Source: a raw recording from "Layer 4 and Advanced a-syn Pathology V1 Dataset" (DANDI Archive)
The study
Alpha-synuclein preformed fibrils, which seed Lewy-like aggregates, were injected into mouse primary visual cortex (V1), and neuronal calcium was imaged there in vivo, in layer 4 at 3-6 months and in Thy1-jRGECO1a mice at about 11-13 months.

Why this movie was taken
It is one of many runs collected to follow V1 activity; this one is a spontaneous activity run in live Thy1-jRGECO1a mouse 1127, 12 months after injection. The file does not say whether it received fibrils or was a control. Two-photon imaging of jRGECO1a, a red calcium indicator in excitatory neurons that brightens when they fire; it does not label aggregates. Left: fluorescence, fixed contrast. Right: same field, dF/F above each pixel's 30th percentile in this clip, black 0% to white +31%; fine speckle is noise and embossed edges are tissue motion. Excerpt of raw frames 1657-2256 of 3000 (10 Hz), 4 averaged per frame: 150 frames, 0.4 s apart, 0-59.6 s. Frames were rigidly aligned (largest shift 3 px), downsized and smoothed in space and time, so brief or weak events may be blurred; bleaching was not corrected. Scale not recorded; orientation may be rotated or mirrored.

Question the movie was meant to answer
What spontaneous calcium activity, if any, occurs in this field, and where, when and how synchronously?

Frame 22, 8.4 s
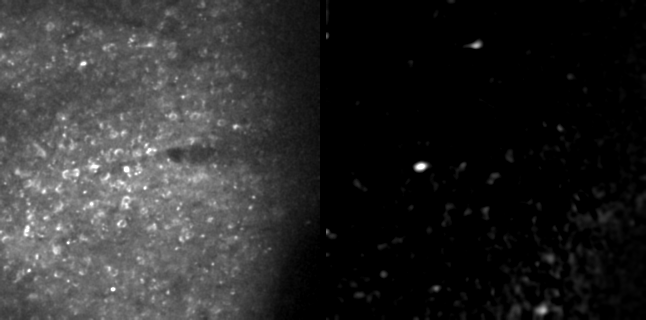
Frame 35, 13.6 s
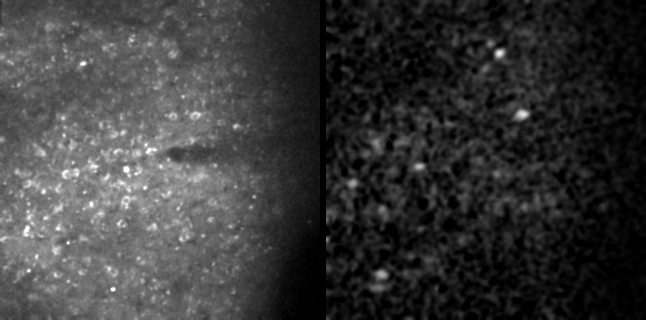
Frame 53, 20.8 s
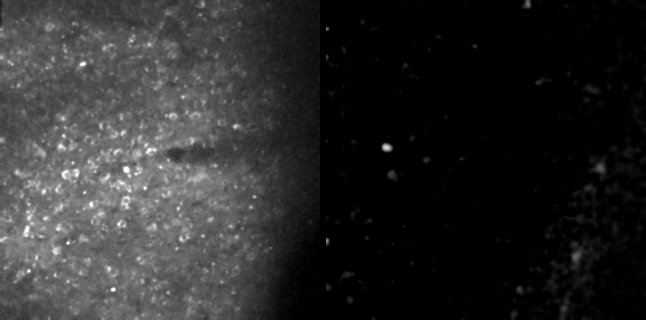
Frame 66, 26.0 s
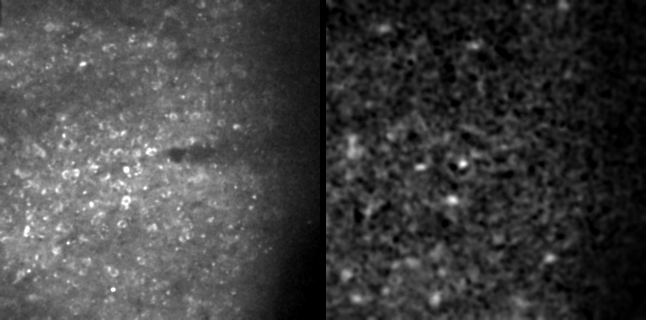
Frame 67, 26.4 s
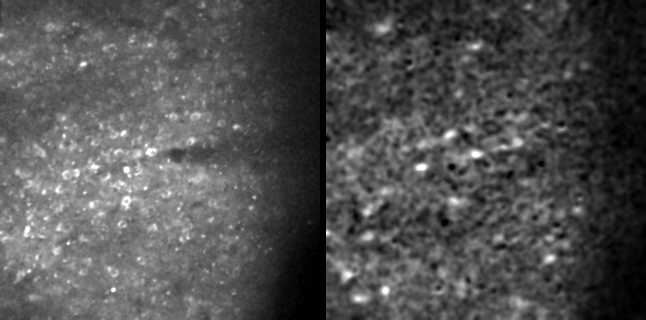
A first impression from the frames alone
Each coactivation ends with one or two neurons still strongly active while the surrounding neuropil is at or below baseline. Frames: at 8.4, 20.8, 28.8 and 53.6-54.0 s nearly all cells and the neuropil have dropped, yet one soma stays clearly raised. The compact cell does this after two events, and it is still weakly raised in several later frames up to 13.6 s. Established: jRGECO1a signals after brief firing usually decay in well under a second. Inference: these cells keep spiking after shared drive ends, through intrinsic plateau or afterdepolarization, private input, or escape from post-event inhibition. Slow calcium clearance in stressed or aged neurons is the rival. The repeated pattern across events is more interesting than any single long transient.

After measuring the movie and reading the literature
Last bright cells are mostly ordinary late fading
After shared bursts of activity in mouse visual cortex one to five cells still look bright on a dark background; in two of four scenes this is ordinary fading stretched by frame averaging, and in the other two the cell stayed up or peaked about 0.8 seconds later than the field, for a reason this clip cannot show.

Tests that could not be run come first: no raw 10 Hz traces, structural channel, movement record or electrophysiology were available, so no cellular cause can be tested. One test also went against an ordinary account, given below.

The four scenes are in the movie. Shared events raise most of the field, the neuropil falls below baseline, and bright somata remain: C at 8.4 and 28.8 s, D at 20.8 s, E at 53.6 s. "One or two" is an undercount in two scenes: 4, 2, 1 and 5 regions exceed 15%.

In two of four scenes nothing unusual is needed. C had peaked at 8.0 s and D at 20.4 s, one frame before the named frame, and both fell like 54 other peaks in the field. This indicator halves in about 0.15 s, but averaging and smoothing stretch that to about half a second, so the processing itself makes them linger. The display also blackens neuropil below its 30th percentile, which exaggerates isolation.

In the other two the signal outlasts the field. E peaks 0.8 s after it, then decays within the usual range. C stays high to about 28.4 s while the field falls, longer than 98% of other peaks at the first step. Late peaks are not rare: 14 of 56 lag by 0.8 s or more. So activity after the shared peak fits two scenes; why it happens is untested.

Chance is less clear than I first wrote. The trough count does not exceed shifted traces at 15% or 30%, but injected cells show that the 15% test misses one or two survivors. Among quiet frames in this movie, strong cells do cluster after events, 5 of 14 against 3 of 51. Fading tails and late peaks would produce that, though I did not model them jointly. Four of five other movies lack the clustering and one shows it slightly. The first reader's refuting condition that lone survivors are equally common at random times is therefore not met here for strong cells.

C, named in two scenes, needs caution. Its trace follows tissue distortion measured with every region masked (r = 0.59, second of 113). It brightens without change in its neighbours, so a movement-related neuron is as possible as axial displacement.

No link to synuclein can be drawn, because the injection is not stated; a related fibril study found unaltered kinetics. Staggered timing within cortical UP states is known. I put ordinary staggered activity at about 70% and a reproducible late-recruited class at 6%.

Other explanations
1. Firing that truly outlasts shared drive through intrinsic plateau, private input or escape from inhibition (about 15%). For: E and C's second event, 2 of 4 scenes; post-event clustering of strong cells. Against: lags of 0.8 s or more are common (14 of 56 peaks); no recurrence above chance (maximum 2 of 4, P=0.72; three ROIs recur vs 1.2 expected). No electrophysiology; the named causes cannot be separated.
2. Slow calcium clearance (about 3%). Against: the same cell C decays at an ordinary rate after 8.0 s and slowly from 28.0 s, which does not suit a fixed clearance fault; D and E decay within range. For: C's half-decay after 28.0 s, 0.97 s, is just above the field's 90th percentile of 0.92 s.
3. Axial or non-rigid motion as the main cause (about 8%); as a contributor for C and U about 30%. For: masked distortion r 0.59 and 0.62, ranks 2 and 1 of 113; motion terms raise R2 from 0.21 to 0.49 for C and 0.13 to 0.73 for U. Against: C brightens in place with unchanged neighbours; D and E show no coupling (0.00, 0.18).
4. Saturation. Display-saturated fraction 2.5% in C, 0.3% in D, 0 in E; sensor saturation not testable, and could flatten C's peak at 28 s (small).

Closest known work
Nearest opened: PMC11934222 (passages), rat frontal units in non-REM sleep; spike timing within UP states varies between cells, and DOWN-state spiking in some neurons is cited (Valero et al. 2021, not opened). Same idea of staggered participation; differs in species, area, state and method. What is left as new is only the setting, aged jRGECO1a mouse V1 with calcium imaging, in one movie.
PMC6181368 (passages): Thy1-jRGECO1a half-decay 110-180 ms by line, 390 ms with virus. Supplies the kernel; no post-event survivors.
PMC8643497 (passages): two-photon imaging 9 months after intrastriatal fibrils; more activity and synchrony, unaltered kinetics; it cites slower decay in an overexpressing model. Different area, indicator and injection; no last-active-cell analysis.
PMC13171287 (abstract only): macaque V1/V4 population coupling and ON/OFF states.
PMC7318612 (abstract only): axial motion artefacts.

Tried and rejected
Claim in my first draft that survivors are "no more numerous than at random": withdrawn. Its 15% count has almost no power for 1-2 cells, its null mixed event peaks with quiet frames, and the low-neuropil comparison went the other way in the main movie. Claim that three other movies show fewer survivors than chance: weakened. After detrending at 15%, only rec_16238438 stays clearly below; 16238429 is marginal (16.2, null 16.3-21.3) and 16238437 is inside its range. Slower decay of survivors: not found except C's second event. Repeat identity: at chance. Lateral drift: residual about 0.55 px at most. Motion: whole-image test repeated with ROIs masked, survived for C and U. Following C in the two other runs of the same mouse: fields did not match (registration 0.08, 0.04). Not possible here: raw 10 Hz deconvolution, movement record, structural channel, electrophysiology.

